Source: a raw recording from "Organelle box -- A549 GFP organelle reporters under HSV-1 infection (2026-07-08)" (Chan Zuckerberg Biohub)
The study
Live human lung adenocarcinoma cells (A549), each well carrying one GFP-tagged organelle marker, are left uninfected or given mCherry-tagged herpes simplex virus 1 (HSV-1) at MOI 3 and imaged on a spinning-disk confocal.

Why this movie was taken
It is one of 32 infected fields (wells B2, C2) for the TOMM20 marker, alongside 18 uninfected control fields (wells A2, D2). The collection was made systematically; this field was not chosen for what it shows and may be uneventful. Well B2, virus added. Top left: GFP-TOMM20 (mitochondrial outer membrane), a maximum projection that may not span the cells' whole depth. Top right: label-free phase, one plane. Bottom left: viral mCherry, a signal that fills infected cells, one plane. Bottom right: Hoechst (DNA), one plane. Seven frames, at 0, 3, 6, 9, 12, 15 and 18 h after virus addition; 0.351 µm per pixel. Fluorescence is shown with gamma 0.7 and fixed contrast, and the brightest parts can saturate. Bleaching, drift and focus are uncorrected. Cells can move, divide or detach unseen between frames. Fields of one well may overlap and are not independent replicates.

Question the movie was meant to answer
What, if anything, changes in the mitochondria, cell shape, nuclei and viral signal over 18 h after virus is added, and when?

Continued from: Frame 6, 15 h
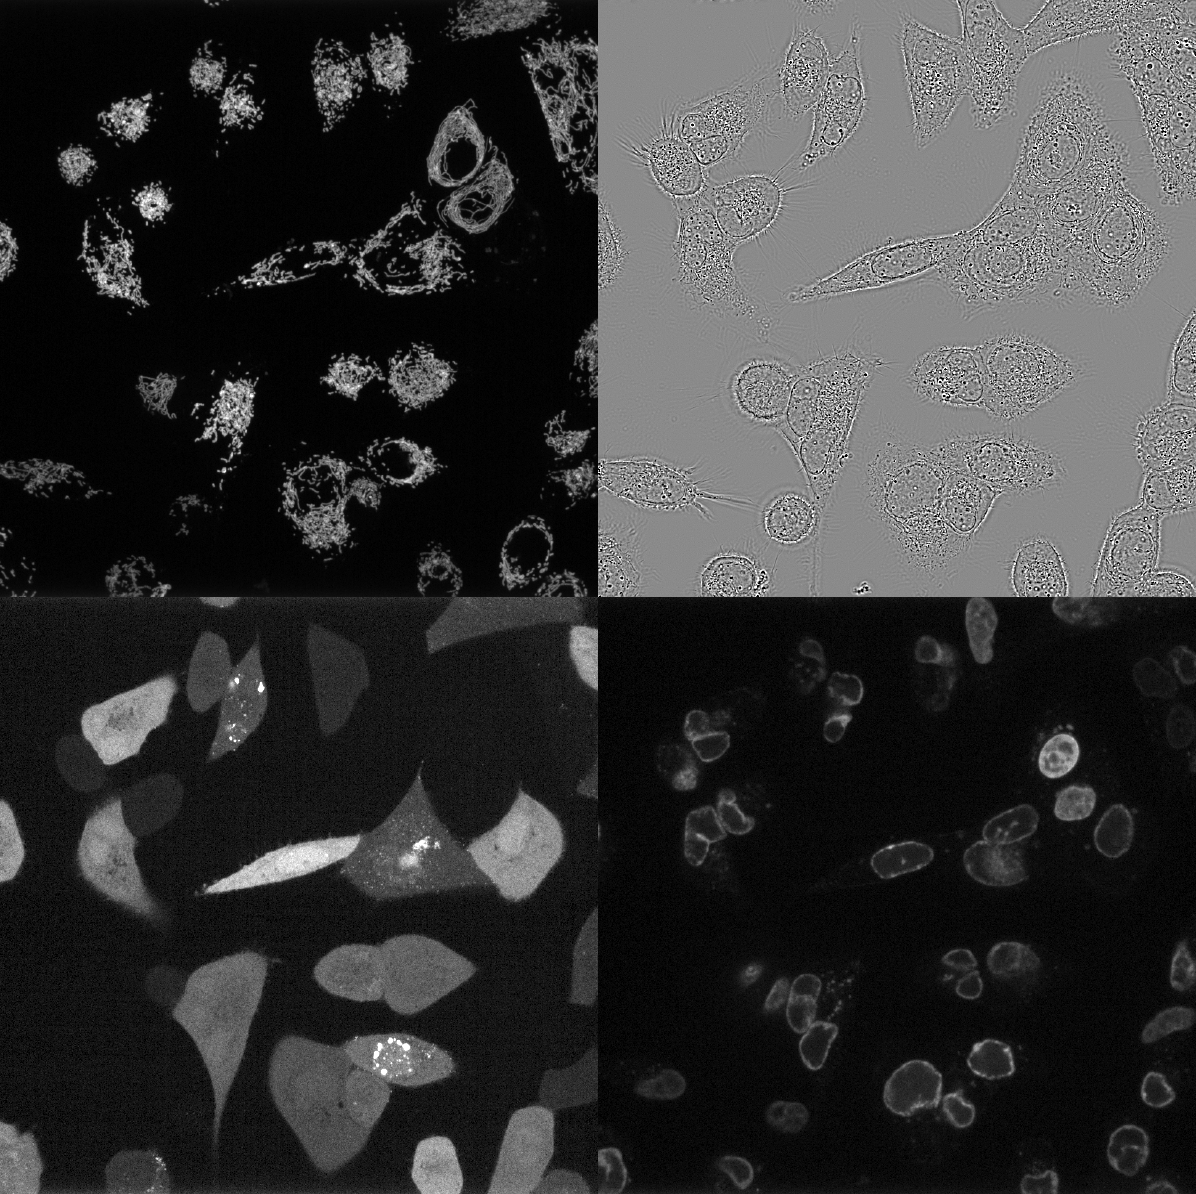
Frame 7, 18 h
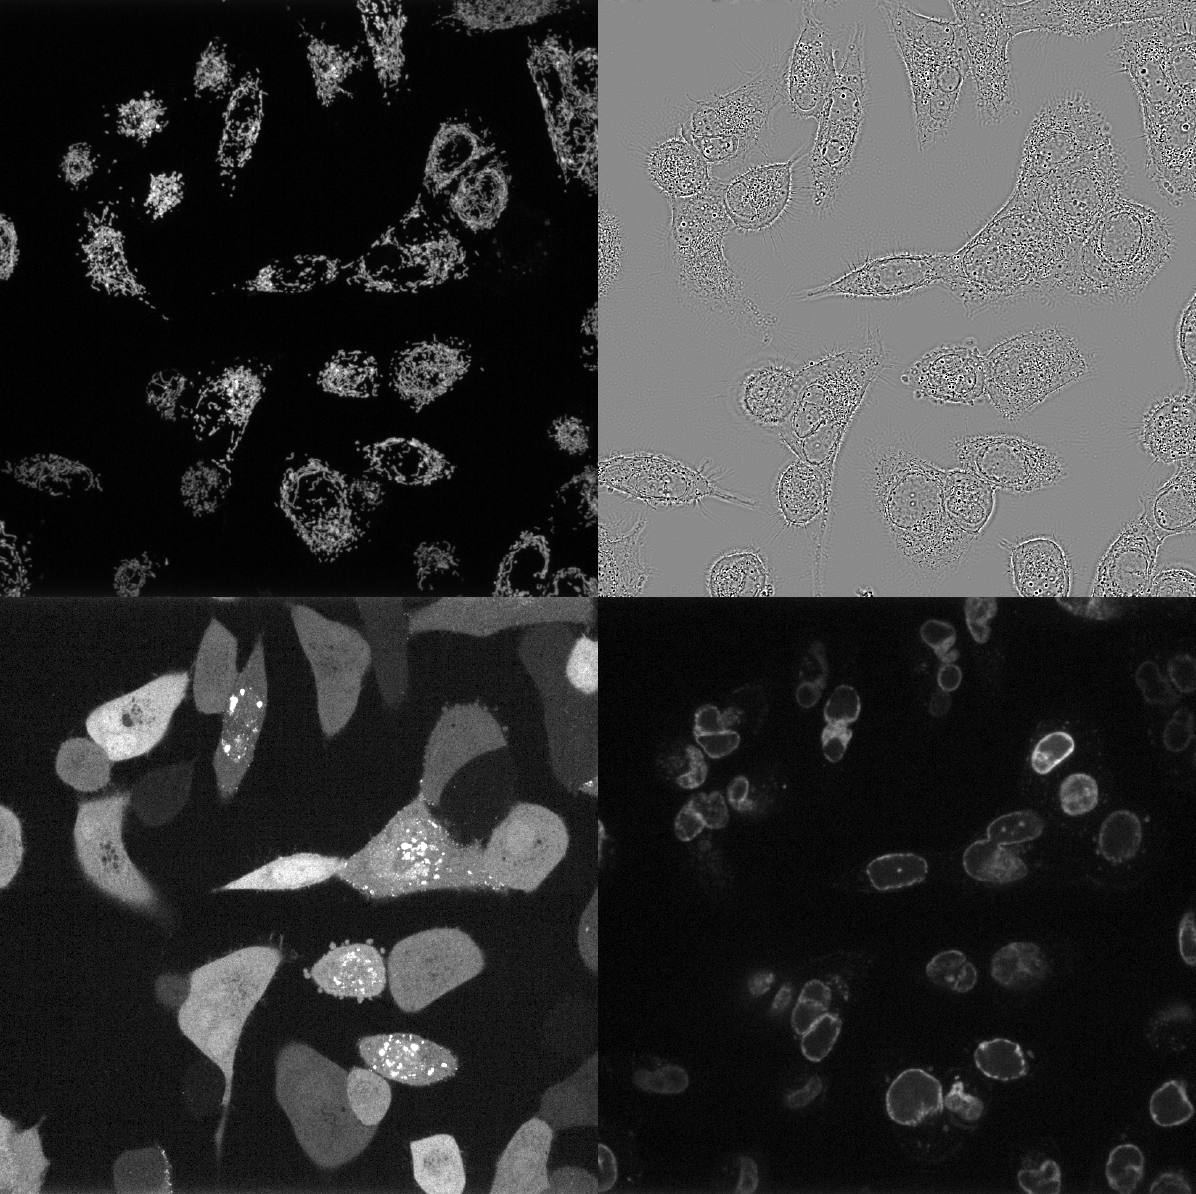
Infection has now reached almost every cell: about thirty-five contain mCherry, and few remain negative, among them a contracted cell at lower left whose mitochondria are also short. The flat cells at upper right that kept long tubules are now clearly positive with shorter mitochondria. Of the two cells with concentric mitochondria, the upper has gained strong mCherry and its textured nucleus has become a bright rim with a clump. The lower has just become faintly positive, with a still textured nucleus, and its mitochondria have also broken into shorter pieces. Fragmentation and detectable reporter thus appeared within the same 3 h, before any obvious DNA rim in that cell, which makes early infection the likelier explanation.

Fragmentation is not universal, since the narrow upper cell with puncta has spread its compact mitochondria into a longer network.

The cell beside the spindle cell has reached the mCherry level of its brighter right neighbour, and the sharp step between them at 15 h is gone. This fits cytoplasmic mixing by cell fusion, though overlap or independent expression is possible.

Puncta have multiplied in that cell and appeared in the left cell of the central pair, which now also blebs. Blebbing suggests the membrane is detaching from a contractile cortex, from late infection or early death. The rounded lower cell has elongated and turned faintly positive, and most infected cells remain attached at 18 h.

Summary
HSV-1 delivers its genome to the nucleus, expresses and copies it there, and remodels the host cell. At 0 h the A549 cells were a spread, cycling layer with varied mitochondria and no mCherry. By 3 h many networks had lengthened modestly, which uninfected fields did not clearly share. By 6 h many mCherry-negative cells had retracted their margins, and one spindle-shaped cell showed the first viral expression. Contraction was strongest by 9 h, when cell cover fell to about two thirds of the field; uninfected layers spread and closed instead. About a dozen cells were positive at 9 h, two dozen at 12 h and thirty-five at 18 h, consistent with variable onset; later rounds of infection may also contribute. From 12 h, several infected nuclei held DNA in a thin rim around a dim interior, as expected if replication compartments displace chromatin. Over the same period many mitochondria shortened, so fission probably outpaced fusion; HSV-1 also fragments mitochondria in human monocytic cells (PMC8609356). Rounding was reversible in the central pair, although its left cell blebbed at 18 h. Most infected cells remained attached, so infection had not yet caused widespread detachment.

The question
Viral signal is clearest: absent at 0 and 3 h, faint in one cell at 6 h, then brighter and in nearly every cell by 18 h. Nuclear rims, suggestive at 6 and 9 h, are convincing from 12 h and common at 15 h. Mitochondria lengthen slightly by 3 h, then fragment in many infected cells from 12 to 18 h, with exceptions. Cells contract from 6 h, before most detectable expression, and later rounding sometimes reverses. Three infected fields contracted and three uninfected fields did not, so the contraction probably follows infection or the inoculum rather than culture conditions. No mitosis is seen after 0 h and nuclear number stays near thirty, whereas uninfected fields keep dividing and gain roughly half as many nuclei again or more. That fits the cell-cycle arrest known for HSV-1 (PMC5676043). Total TOMM20 signal roughly halves, while uninfected fields hold or gain; loss of host protein is possible, but a maximum projection undercounts mitochondria stacked in contracted cells. Few wells, three-hour gaps, single-plane nuclei and uncertain tracking limit causes and the order of events within a cell.

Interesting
1. Mitochondrial remodelling may precede the reporter. One of two left-hand cells that rounded at 12 h had long tubules at 9 h and compact, shortened mitochondria at 12 h without mCherry, then turned positive at 15 h. At upper right, by contrast, a cell's concentric tubules broke up within the same 3 h as its first faint mCherry. Rounding itself can compact mitochondria, so confidence is low. Test with faster imaging and immediate-early protein staining, against the uninfected controls.

2. Infected cells may fuse. At 15 h a rounded and a narrow cell, fivefold different in mCherry at 12 h, had given way to one broad cell with even signal and several nuclei. At 18 h the cell beside the spindle cell matched its right neighbour, which had been more than twice as bright, with no step between them. The neighbour's mitochondria remain almost GFP-free, so mixing is incomplete or the cells merely overlap. Confidence is moderate at most; test with differently labelled cells, membrane dye and fusion-defective virus.

3. mCherry puncta accumulate only in some cells, and not simply the brightest. They could be lysosomes, protein aggregates or viral assembly sites. The accumulation is clear, its identity unknown; test with LAMP1, capsid and glycoprotein staining, or correlative electron microscopy.

